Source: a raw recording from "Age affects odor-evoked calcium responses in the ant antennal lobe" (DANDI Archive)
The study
The authors image odour-evoked calcium in the antennal lobe of living clonal raider ants (Ooceraea biroi), and ask whether odour coding differs between young, nurse-like ants (about two weeks old) and older, forager-like ants (about two months old). Ants received five general odorants, two alarm pheromones or paraffin oil solvent.

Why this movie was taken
It is one recording of many, not chosen for what it shows. A 60-day-old worker received 48% 4-methyl-3-heptanone (alarm pheromone), triggered from 2.4 to 7.4 s. Orco-positive olfactory sensory neurons express GCaMP6s (brighter when calcium rises); their axons end in the glomeruli. Right antennal lobe; up is lateral, right anterior. Top row: mean of 4 planes 25-70 µm deep; bottom: mean of 4 planes 85-130 µm deep. Left: fluorescence. Right: dF/F against the first 3 volumes (dark grey no change, brighter a rise, black a fall). Two-photon, 40 volumes 1.21 s apart, 0-47.18 s; 0.385 µm per pixel. Only 8 of 33 planes are used, so some glomeruli are missed. Planes are aligned in x and y, but depth motion remains and can cause flicker or mottling; bleaching is uncorrected and can cause slow dimming.

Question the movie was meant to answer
Does calcium in the sensory axons change around the odour presentation in this older ant and, if so, where, when and for how long?

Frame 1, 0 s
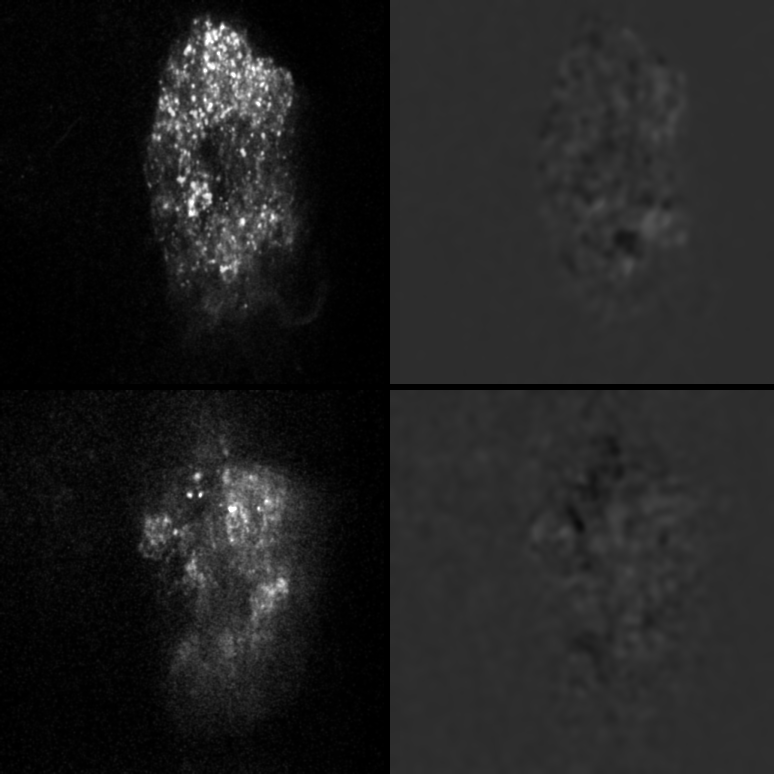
The axon terminals of Orco-positive olfactory sensory neurons fill the ant's right antennal lobe and are at rest, since the odour will not be triggered until 2.4 s. Their cell bodies lie in the antenna. In insects generally, neurons sharing an odorant receptor converge on the same glomerulus, where they synapse onto projection neurons and local interneurons. Odour binding opens receptor–Orco cation channels, spikes travel to the terminals, and calcium enters there and drives transmitter release. GCaMP6s therefore reports the sensory input to the lobe, not the output of projection neurons.

Resting fluorescence outlines the innervated neuropil: dense, punctate terminals in the shallow planes, brightest laterally, and in the deep planes separate clumps that are probably glomeruli or groups of them, including one at the posterior edge. This brightness reflects indicator amount and axon density as well as calcium, so a bright clump need not be an active one.

The dF/F maps show only weak mottling, with small paired lighter and darker patches that fit slight depth motion better than firing. This volume also belongs to the baseline, so values near zero are expected. The test is whether the alarm pheromone recruits a few glomeruli or many, and how long their calcium stays raised.

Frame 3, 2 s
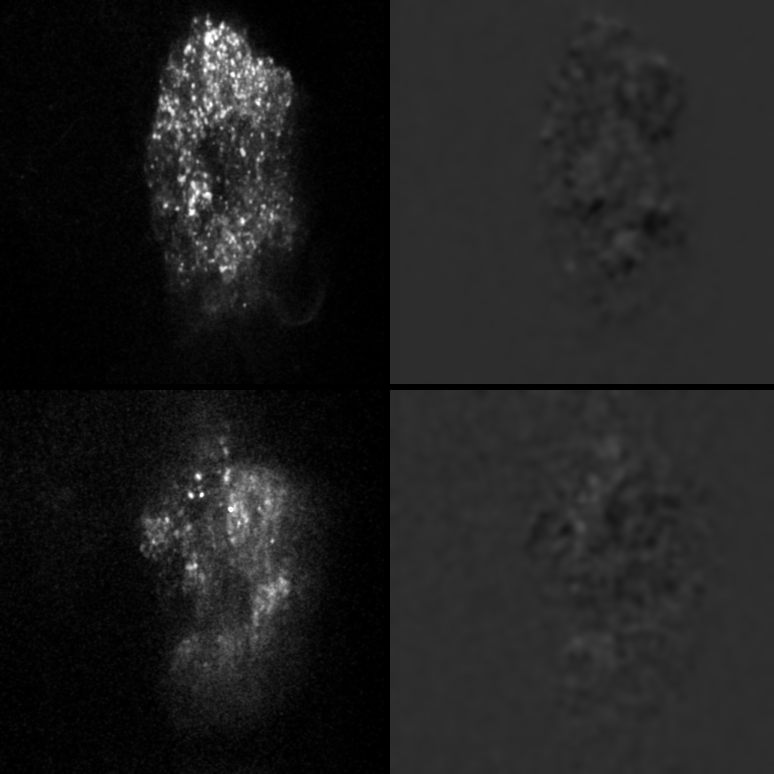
The sensory axons show no recognisable odour response yet. The same terminals and clumps keep much the same resting brightness, so calcium entry is probably still at its resting level. This volume is acquired just as the odour is triggered, and the pheromone must still travel to the antenna, bind receptors and drive spikes into the lobe before GCaMP6s can report them.

The faint dF/F pattern has largely reversed. A medial-anterior patch in the shallow planes that was slightly raised at 0 s is now slightly reduced, while a lateral strip in the deep planes has gone from reduced to slightly raised. Slow tissue movement in depth would do this, carrying terminals into and out of the imaged planes. The reversal is also partly built in, because these three volumes form the baseline and their deviations must roughly cancel. It therefore gives no evidence of excitation or inhibition, but it sets the size of fluctuation that a real glomerular response must exceed.

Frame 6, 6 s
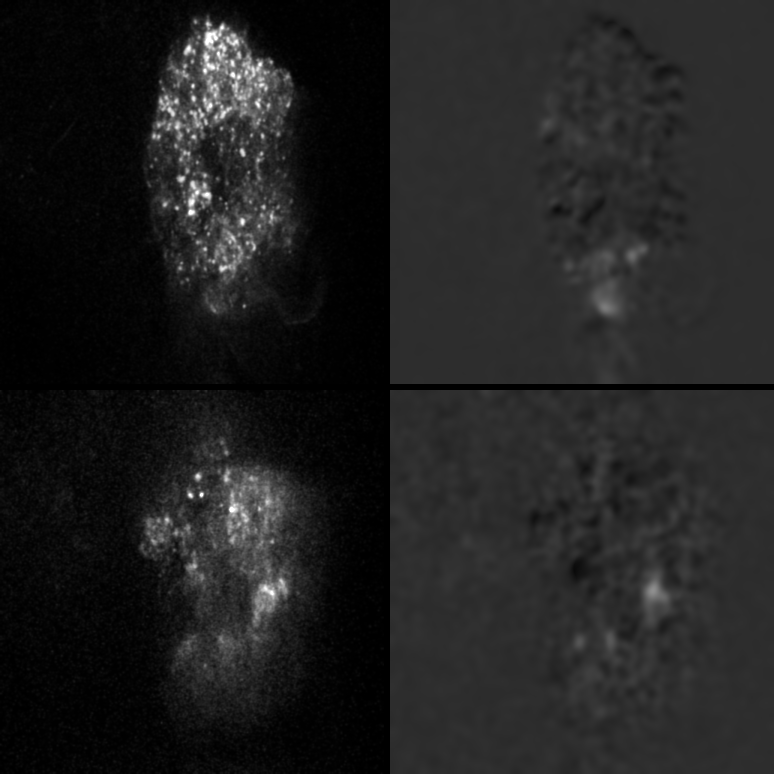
The alarm pheromone has probably begun to drive a small subset of the sensory axons. By 6 s calcium has risen by about 40% in a compact clump of terminals in the anterior-medial part of the deep planes, which brightened in place. The same clump may already have started at 5 s, when it was about 10% up against baseline swings of about 5%; at 4 s it showed nothing. The rise therefore begins about 2.4-3.6 s after the trigger. Odour travel to the antenna probably accounts for most of this delay, since transduction and GCaMP6s are faster.

A dim rounded structure at the medial edge of the shallow planes brightens even more abruptly, by about 75%. It is more probably a glomerulus shifting into the imaged depth than calcium entry, because the same structure flashes in this ant's ethanol trial and the lobe is moving now, with fine light-dark banding and a darkened lateral-anterior rim. The weaker rises just lateral to it and medially at depth are open to the same doubt, and the dark patches are not evidence of inhibition. Most of the sampled neuropil shows no clear rise.

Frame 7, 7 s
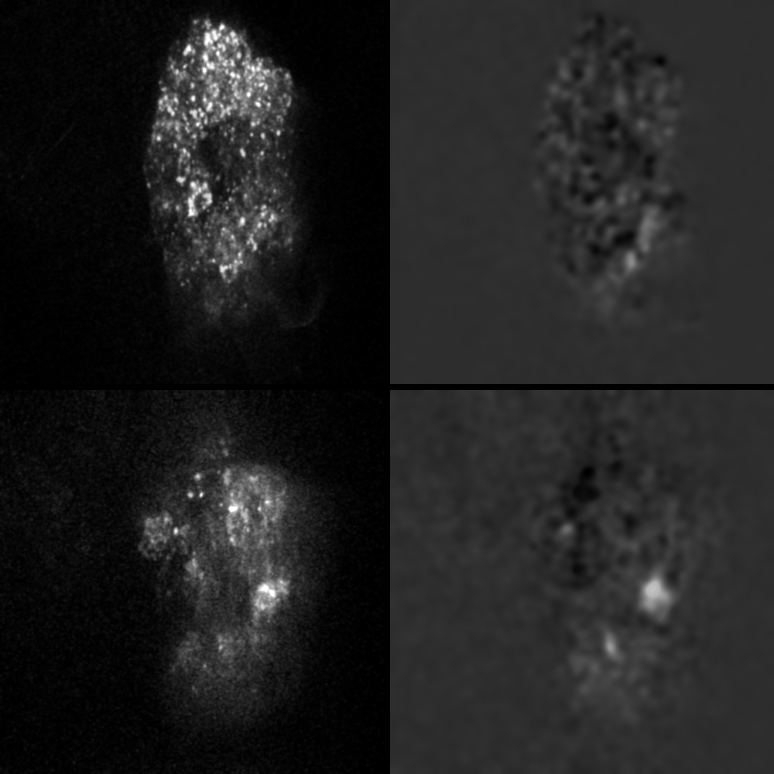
The alarm pheromone is now driving a sustained calcium rise in one anterior-medial clump of sensory terminals in the deep planes, probably one glomerulus or a few neighbours. The clump has grown from about 40% to about 70% above baseline at the same site, in both fluorescence and dF/F, as expected if spikes keep arriving while the odour valve is still open and GCaMP6s accumulates the signal. A smaller medial focus at depth also strengthens, within a faint diffuse rise. A similar diffuse medial rise appears around the odour in this ant's ethanol trial, so depth movement is the likelier cause of the diffuse part, and the focus may share it.

The shallow medial focus has largely faded, along with its rounded outline, within one volume. GCaMP6s decays too slowly for that, so a structure moving through the imaged depth fits better than calcium. The weak rise just lateral to it has extended along the shallow anterior-medial edge and reaches about 40%, but remains uncertain.

Coarser mottling and dark patches over terminals elsewhere point to further depth movement rather than inhibition. Recruitment still looks sparse.

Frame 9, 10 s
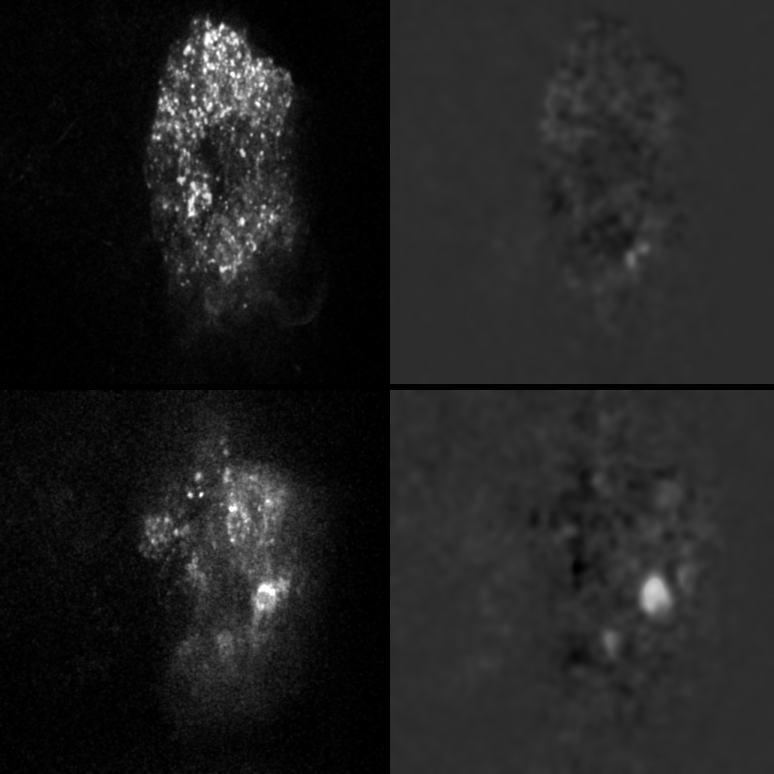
The main responding glomerulus, or small group, goes on gaining calcium just after the odour command ends at 7.4 s. The anterior-medial clump at depth climbs from about 70% above baseline at 7 s to 85% at 8 s and 90% at 10 s. Residual pheromone may still be driving spikes, given the late onset, and slow GCaMP6s decay would prolong the signal; this recording cannot separate the two.

The smaller medial focus stays in place but weakens by 10 s, as the diffuse rise around it disappears. Because the two fade together, depth movement could have contributed to both. A small remnant of the shallow anterior-medial rise persists at about 25% while the mottling around it has largely subsided, so a weak real response there is plausible.

Two fainter rises appear beside the main clump: a narrow strip along its anterior side, and a patch lateral to it. In another trial of the same pheromone in this ant both places also rise, and with ethanol the lateral patch falls and the strip rises by only about 10%. Weak recruitment of neighbouring glomeruli is therefore possible, although the strip could be the displaced edge of the main clump. Most sampled terminals remain near baseline, so recruitment still looks sparse.

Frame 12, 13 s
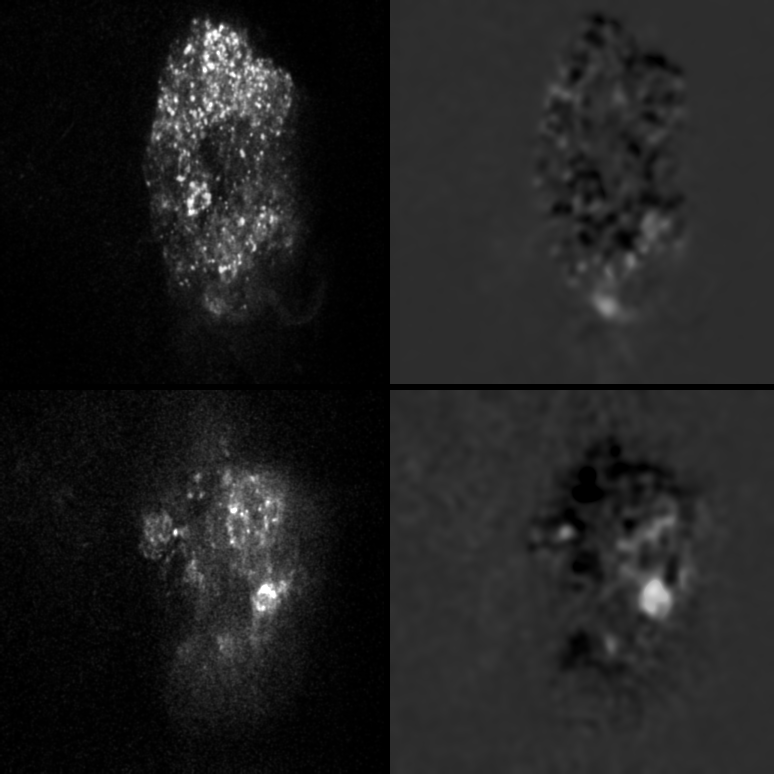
The main responding glomerulus, or small group, still holds raised calcium more than 5 s after the odour command ended. The anterior-medial clump at depth stays about 90% above baseline in all three volumes, even as the lobe shifts at 13 s, so its sensory input shows no sign of falling yet. The smaller medial focus holds at about 25-35%.

The shallow medial focus reappears with its rounded outline at 11 s, is almost gone at 12 s and returns at 13 s. GCaMP6s decays too slowly to switch off and on like this, which strengthens the case for a structure moving through the imaged depth. The dark patches that spread at both depths at 13 s, including a small one in the posterior-medial part of the deep planes, fit the same movement better than inhibition.

Lateral to the main clump, a faint rise grows to about 35% and becomes a ridge at 13 s. Movement probably adds to it, but the same place rises by about 40% in this ant's other trial of the pheromone and falls with ethanol, so weak recruitment of neighbouring terminals is likely. The narrow strip anterior to the clump also persists.

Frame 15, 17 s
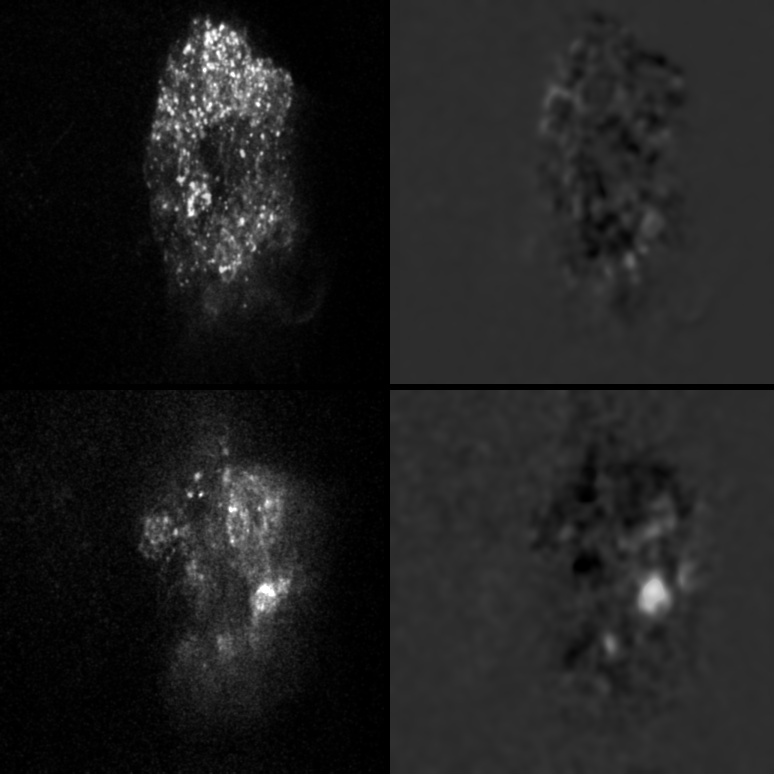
The main responding glomerulus, or small group, shows no decline almost 10 s after the odour command ended. The anterior-medial clump at depth stays about 85-95% above baseline through 15, 16 and 17 s. GCaMP6s decay alone, typically a few seconds at most, should have produced an obvious fall by now. Continued calcium entry is therefore more likely, because pheromone lingers at the antenna or its receptor neurons keep firing; in flies, intense odour pulses leave receptor neurons firing after the pulse ends [PMC4994068]. Slow calcium clearance from the terminals could add to it.

The smaller medial focus at depth is clear at 16 and 17 s, at nearly 40%.

By 17 s many dark patches have shrunk, as if the tissue were moving back toward its baseline depth. The ridge lateral to the main clump loses its outline with them but keeps a rise of about 25%, and the strip anterior to the clump also remains, so both may include weak, lasting responses. The shallow medial focus has gone by 16 s, again fitting movement. A fading shallow anterior-medial rise outlasts it and remains a possible weak response.

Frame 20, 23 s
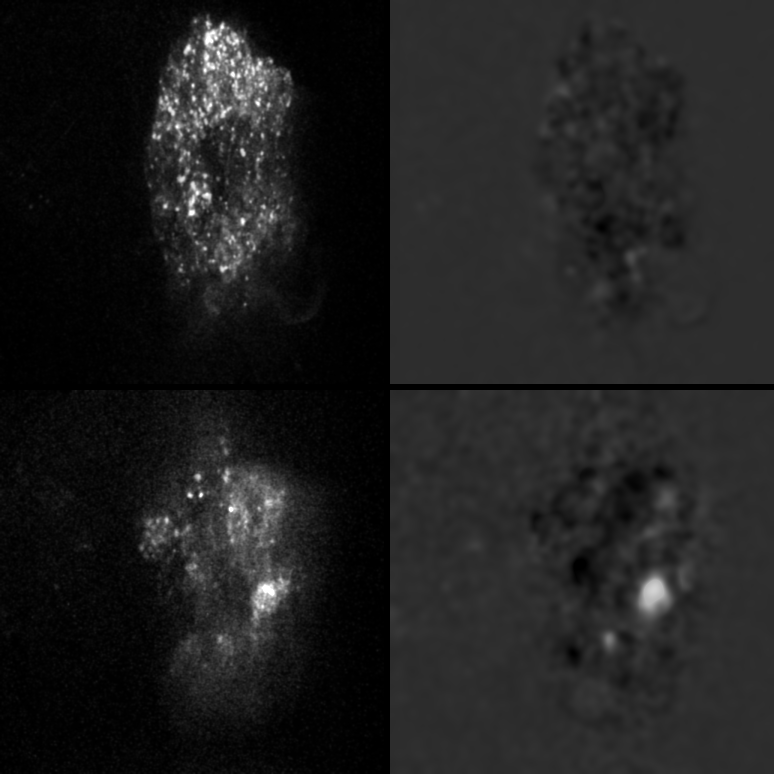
The main responding glomerulus, or small group, is still strongly active more than 15 s after the odour command ended. The anterior-medial clump at depth stays about 93-98% above baseline from 18 to 23 s, even as the surrounding mottling changes, so displacement alone is unlikely to explain it. This plateau, far outlasting typical GCaMP6s decay, suggests that its receptor neurons keep firing with little net adaptation. Pheromone lingering at the antenna could do this, and so could a slow-closing receptor: in flies, a 0.5 s pulse of certain odorants keeps one receptor's neurons firing for minutes [PMC4735300]. Slow calcium clearance remains possible.

The smaller medial focus at depth dims around 19-22 s and is clearer again at 23 s without moving. A weak response and depth flicker cannot be separated there.

The ridge lateral to the main clump breaks up, but a rise of about 15-25% remains at its centre, as expected if a weak response outlasts the displacement that shaped the ridge. The shallow anterior-medial rise declines smoothly to a thin trace by 23 s, so a weak response may be ending there. A dark spot posterior to the main clump persists but has shrunk since 18 s; lasting displacement remains likelier than inhibition.

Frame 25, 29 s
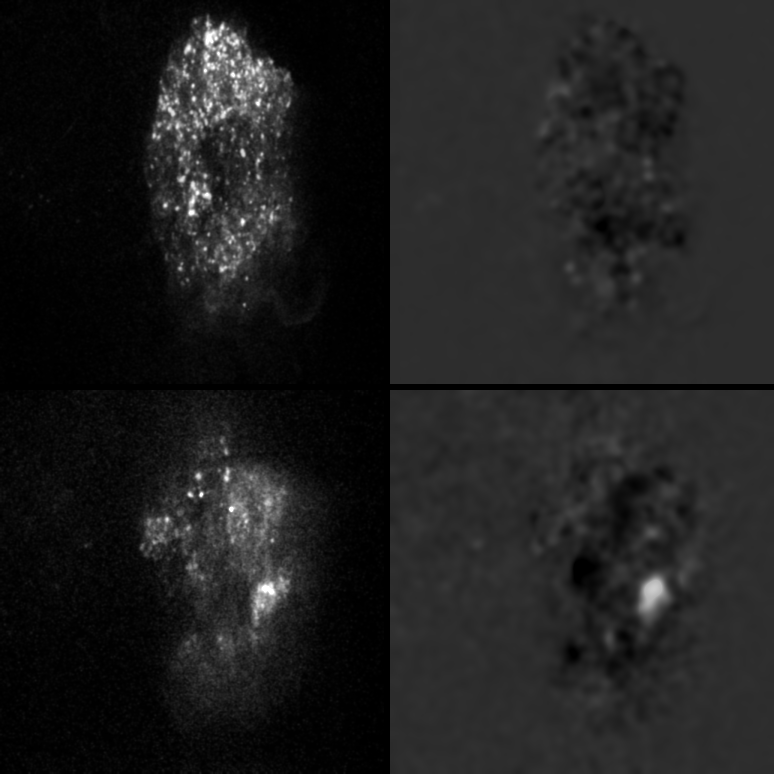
The main responding glomerulus, or small group, still holds raised calcium more than 20 s after the odour command ended. The anterior-medial clump at depth stays bright and in place throughout, easing from about 95% above baseline to 86% by 28-29 s. The rest of the deep lobe has also dimmed by about 7-8%, so bleaching or slow displacement could explain most of this, and weakening sensory input is not yet shown. Continued firing to lingering pheromone remains a likely cause.

The smaller medial focus at depth fades from 23 s to a faint trace by 29 s, so any weak input there may be ending. Diffuse medial patches come and go at 24 and 28 s, too briefly for GCaMP6s decay, so depth movement still clouds this reading. The shallow rounded focus likewise flashes at 25 s and disappears.

The dark spot posterior to the main clump has enlarged again, so its earlier shrinkage was not a steady recovery. Displacement or bleaching could explain it; lasting inhibition of these terminals is possible but unproven.

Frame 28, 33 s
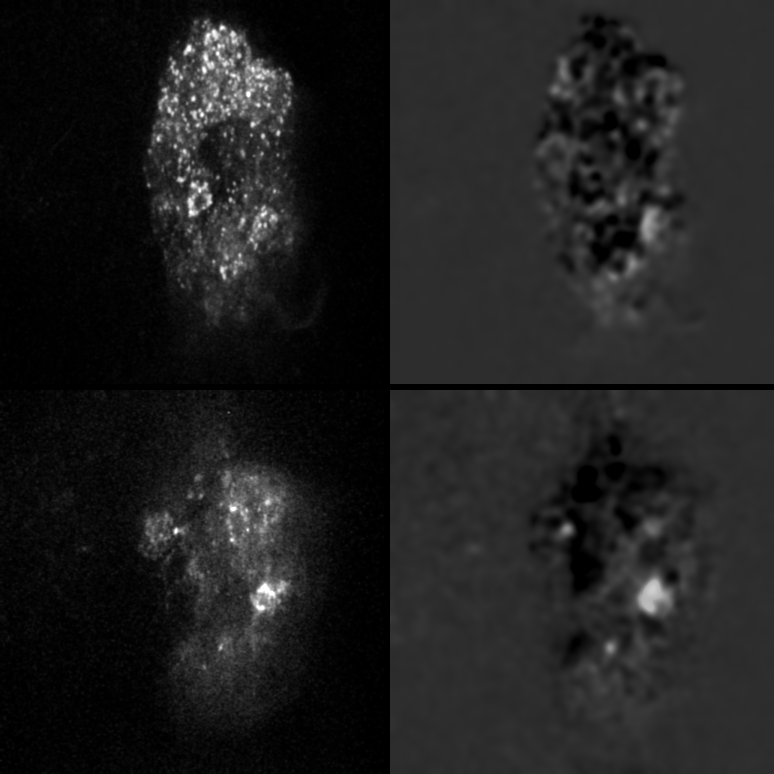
The main responding glomerulus, or small group, still holds raised calcium about 25 s after the odour command ended. The deep anterior-medial clump is nearly unchanged, at about 83-87% above baseline, through 33 s. Continued firing to lingering pheromone remains a likely cause.

At 33 s the lobe shifts abruptly in depth within one volume. Bright lateral puncta in the deep planes largely disappear, rounded glomerulus-like outlines appear in the shallow planes, and light-dark patches spread at both depths. The main clump becomes rounder at the same moment, probably because a different slice through it is being sampled, so its shape and exact strength here say little about calcium. Its survival through the shift still supports a real response.

The smaller medial focus at depth behaves differently: almost absent at 30-31 s, it jumps back to nearly 40% with the shift. Its brightness therefore depends strongly on depth, which weakens the case for a real response there.

The new shallow anterior-medial rise lies close to the deep clump's lateral-medial and anterior-posterior position, but it appears with the displacement and probably reflects terminals carried into view. The widened dark area posterior to the main clump likewise favours displacement over inhibition.

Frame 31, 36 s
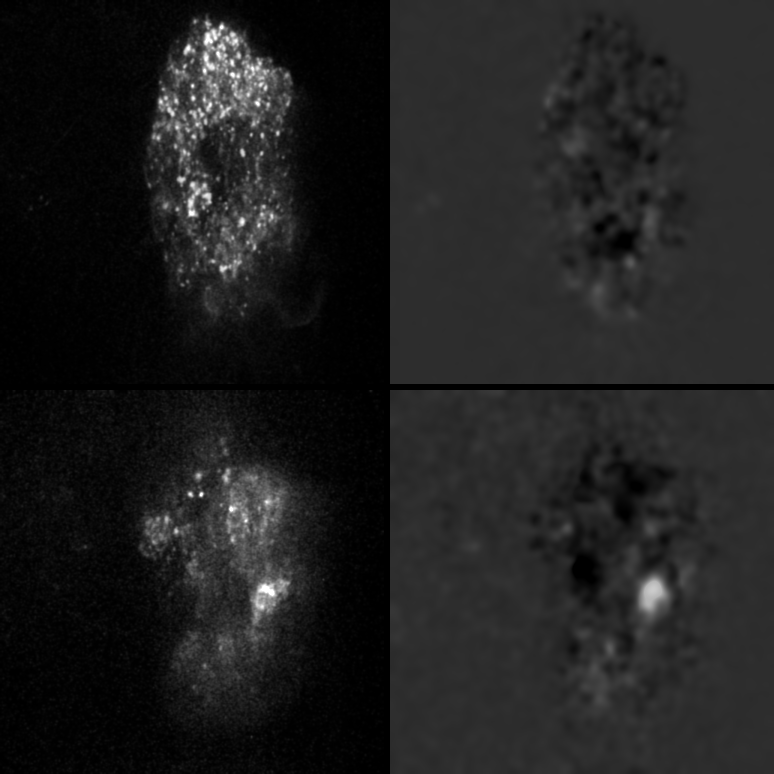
The main responding glomerulus, or small group, keeps its calcium high about 29 s after the odour command ended, while the tissue around it drifts back toward its earlier depth. The deep anterior-medial clump stays bright and in place through all four volumes, and by 36 s it is again narrower and elongated, as before the shift. Its rounder outline at 33 s was therefore a different slice through the same active terminals, not recruitment of neighbours.

The lobe moved abruptly but recovers gradually over about 3 s, perhaps as a muscle contraction relaxes. Lateral puncta reappear at depth, and the shallow mottling fades. The shallow anterior-medial rise shrinks to a faint streak in step with this recovery, supporting displacement as its main cause.

The smaller medial focus is again only a trace. The dark spot posterior to the main clump outlasts most other dark patches, so incomplete return, bleaching or a real calcium decrease all remain possible.

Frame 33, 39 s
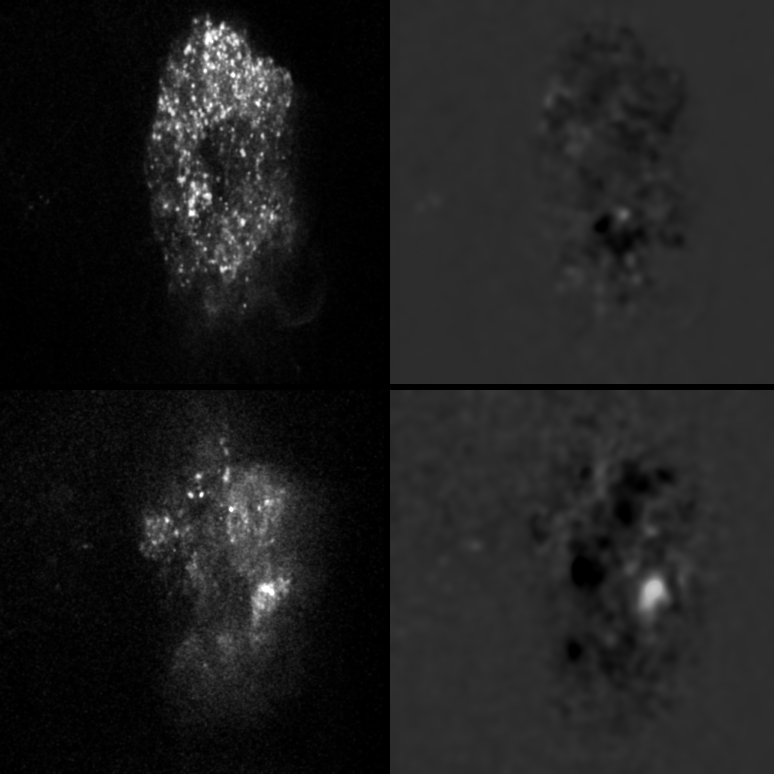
The main responding glomerulus, or small group, still holds raised calcium more than 30 s after the odour command ended. The deep anterior-medial clump stays bright and in place, about 80% above baseline at 39 s and slightly narrower. It has lost little more than the rest of the deep lobe, which is about 9% below its baseline, so bleaching can explain most of the slow fall since the plateau. Continued firing, or slow calcium clearance, remains more likely than indicator decay alone.

The shallow medial focus flashes with its rounded outline at 38 s and is nearly gone at 39 s, again too fast for GCaMP6s decay and therefore probably movement. The smaller deep medial focus is now barely distinguishable, and the tissue around it has slipped slightly below baseline, so no sustained input is evident there.

The dark spot posterior to the main clump persists while most of the shallow mottling fades, and the smaller, more medial one, faint at 36 s, is clear again at 38-39 s. Their persistence makes brief flicker a poor explanation, but lasting local displacement, bleaching and reduced resting calcium cannot be separated here.

